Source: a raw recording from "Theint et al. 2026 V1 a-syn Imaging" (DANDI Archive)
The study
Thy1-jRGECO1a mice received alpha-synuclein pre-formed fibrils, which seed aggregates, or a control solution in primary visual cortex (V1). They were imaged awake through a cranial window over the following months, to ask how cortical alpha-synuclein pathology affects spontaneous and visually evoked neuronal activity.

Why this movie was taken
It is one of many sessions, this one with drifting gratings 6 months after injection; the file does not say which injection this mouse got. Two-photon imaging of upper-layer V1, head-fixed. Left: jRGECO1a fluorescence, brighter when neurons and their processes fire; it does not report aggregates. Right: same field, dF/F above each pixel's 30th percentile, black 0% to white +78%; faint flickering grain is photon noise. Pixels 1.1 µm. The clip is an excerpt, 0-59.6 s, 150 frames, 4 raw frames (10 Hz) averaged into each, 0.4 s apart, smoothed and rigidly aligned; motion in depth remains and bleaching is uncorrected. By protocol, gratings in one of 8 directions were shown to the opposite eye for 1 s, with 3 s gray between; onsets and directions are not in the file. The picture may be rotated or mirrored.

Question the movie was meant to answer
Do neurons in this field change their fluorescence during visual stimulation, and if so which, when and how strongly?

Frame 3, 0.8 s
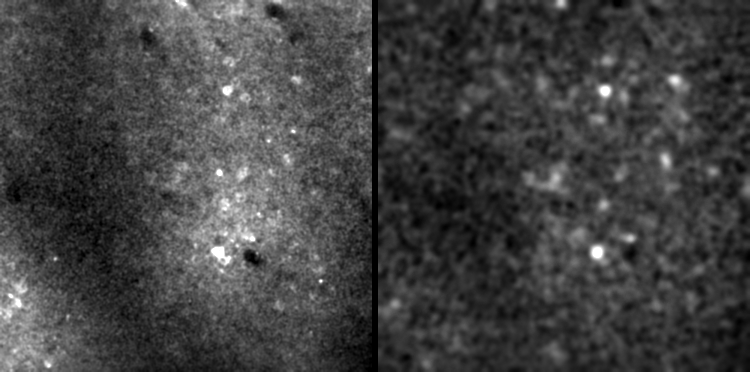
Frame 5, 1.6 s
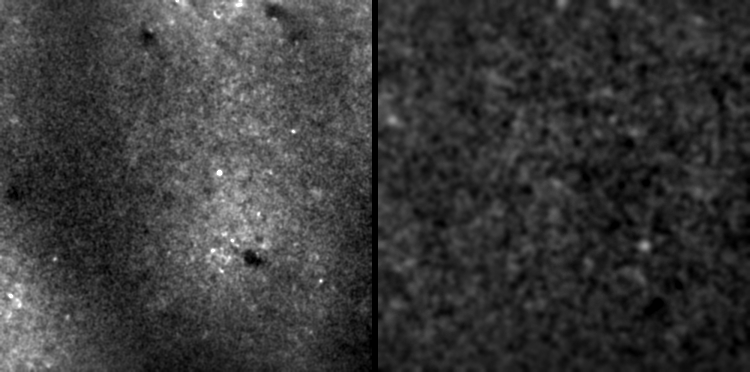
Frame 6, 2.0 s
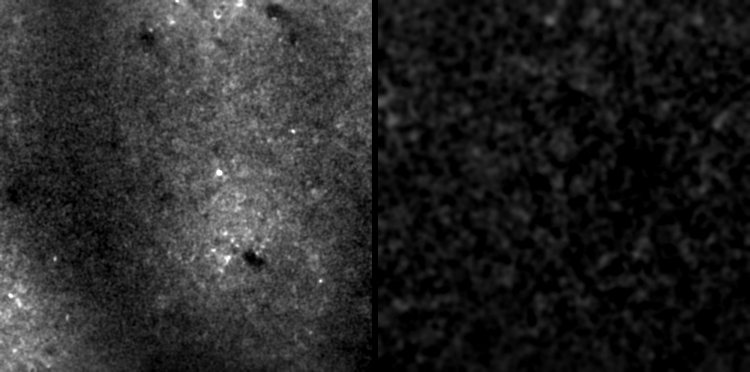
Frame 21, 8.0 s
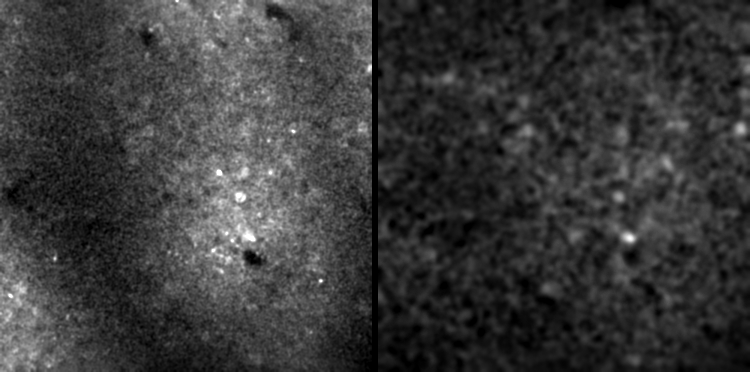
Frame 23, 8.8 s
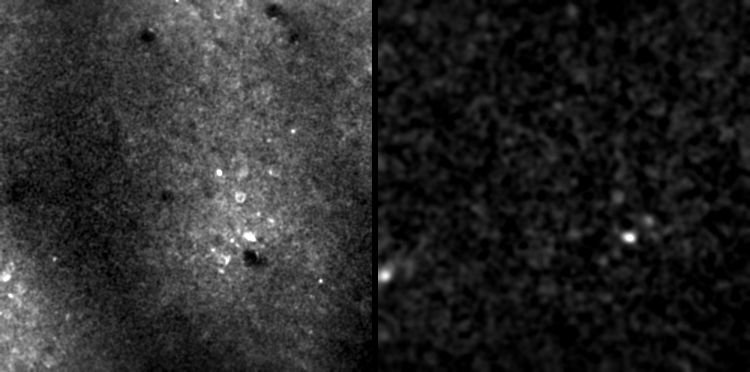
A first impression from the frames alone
The same group of neurons appears to fire together again about 36 s later. Seen: the upper-central cell that saturates at 0.8 s lies at the same place as the leader at 36.8-37.2 s. By eye in the close-ups, three other raised profiles also coincide: one just below the leader, one right of centre, and one beside the lower vessel. The upper-right profile is strong at 0.8 s and again at 35.2-35.6 s. The two cells nearest each other in this group were already raised at 0.0 s. The notes stressed changing membership and did not report this repeat. The match is partial: the strong cluster cell at 0.8 s does not lead at 37.2 s. Inference: a repeated grating direction could recall the set, since the gap is close to nine 4 s trials. A spontaneously reactivated assembly is the alternative.

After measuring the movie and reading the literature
Three V1 cells co-fire twice, 36 s apart
In one recording of a mouse's visual cortex, the same three nerve cells lit up together at about 0-1 s and again at about 37 s inside larger, mostly different groups, and with only two events and no record of the stimuli the cause cannot be told.

The test that would settle the cause, matching both events to grating onsets and directions, cannot be run because the file lacks them. What follows is two events in one movie.

Seen: three cells are firm in both. The leader, in the upper centre, reaches 19 noise units at 0.8 s and 18 at 37.2 s and is nearly silent otherwise; one cell just below it and one right of centre rise with it. They look like somata and registration is good, and the numbers come from the fluorescence panel, so display scaling did not make them. The clip begins with the first event already under way, so its onset is cut off, and averaging hides order below 0.4 s.

"The same group" is too broad. Seven of 18 active profiles from the first event are among 26 in the second. The upper-right cell peaks three frames earlier, in a separate burst; the bright cluster cell does not return. The vessel-side profile, visible in the dF/F panel, is not confirmed by measurement. Whether the overlap exceeds chance depends on the test: p=0.22 for pattern correlation across the movie and 0.10 when burst size is kept, but 0.003-0.007 for strong activity in rarely active cells.

Untested is the cause. Gratings do drive this field: 10 of 154 profiles are locked to 4 s, against 1.5 expected; all four grating movies show this (10, 7, 7 and 34 cells) and both black-screen movies show none. But none of the four cells followed is itself locked, though cells tuned to one direction might not be. The appealing 36 s gap is not diagnostic: strong burst pairs fall near multiples of 4 s in 5 of 10 cases here and in 7 of 10 in the same field without gratings. Another burst pair shares six profiles 19.2 s apart, off the cycle. The events also begin at a different point of the cycle from most reliably locked cells.

The same field before a black screen gives one weak, staggered episode in which three of the four cells rise within four frames, without the cell right of centre (p=0.016 or 0.056 by control). Elsewhere the cells do not co-vary. This is a hint only.

I put shared visual drive at 40%, spontaneous or state-linked recurrence at 35%, chance overlap at about 25%. All are ordinary: recurring V1 ensembles, evoked and spontaneous, are established, nearest in PMC8376248 and PMC11015011. The source paper could not be opened. Nothing here bears on alpha-synuclein. Low interest.

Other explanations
1. Spontaneous or behavioural-state recurrence (about 35%). For: both events are large bursts, the second preceded by another at frames 89-91; frames 28-30 and 76-78 share 6 ROIs at 19.2 s, not a whole number of trials; black-screen movies of this mouse contain 10 and 62 burst pairs sharing at least 4 ROIs. In the same field at frames 40-43 without gratings: leader 4.7, lower cell 5.5, upper right 6.3. Against: that episode is staggered and omits the cell right of centre (0.8 at most); template r=0.35, p=0.016 by shifting cells but 0.056 by permuting the template; core-pair correlations outside the events are only -0.13 to 0.12. No running or pupil record.
2. Chance overlap of two big bursts picked by eye (about 25%). For: p=0.10 with burst size kept, p=0.22 by vector correlation. Against: p=0.003-0.007 for strong rare activity.
3. Motion, focus, neuropil, splice or processing artefact (under 3%). Against: checks. Averaging 4 raw frames blurs order below 0.4 s; rigid alignment and contrast cannot create cell-shaped transients; the dF/F panel was not used for the numbers. The excerpt does cut off the start of the first event, so its onset is unseen.
4. Alpha-synuclein effect: not testable.

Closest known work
Nearest: PMC8376248 (opened, passages). Same: awake mouse V1 layer 2/3; recurring spontaneous and grating-evoked ensembles found by frame similarity with circular-shift controls. Differs: no alpha-synuclein, one orientation repeated 50 times, tracked over weeks. Nothing of biological substance is left as new here; only this mouse and indicator differ.
PMC11015011 (opened, passages). Same: awake V1, 8 directions, ensembles recur with the preferred orientation and contain mixed tuning. Differs: known stimulus times and many repeats.
PMC8643497 (opened, passages): alpha-synuclein fibrils and pairwise correlations around whisking; no repeated-set result in the passages read.
PMC4338011 (not opened; abstract only): spontaneous and evoked ensemble patterns in V1 awake and under anaesthesia.

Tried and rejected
- Onset phase from the acquisition clock: average responses line up across grating movies, suggesting gratings locked to acquisition, but gray-first and grating-first orders both fit; late gray versus early grating is unresolved.
- Directions from trial similarity: trials 0 and 9 rank second at r=0.14, spread 0.07; no clean 8-direction structure.
- Lag near a multiple of 4 s as evidence for gratings: rejected, also common with a black screen.
- Same-phase excess after removing average response: 99th percentile 0.268 vs 0.253, same-phase mean lower.
- Set co-firing outside the events: none.
- A check's named-cell table used a wrong array axis; replaced by a check.
- The 4-month movie of this mouse is another field (registration r=0.06).

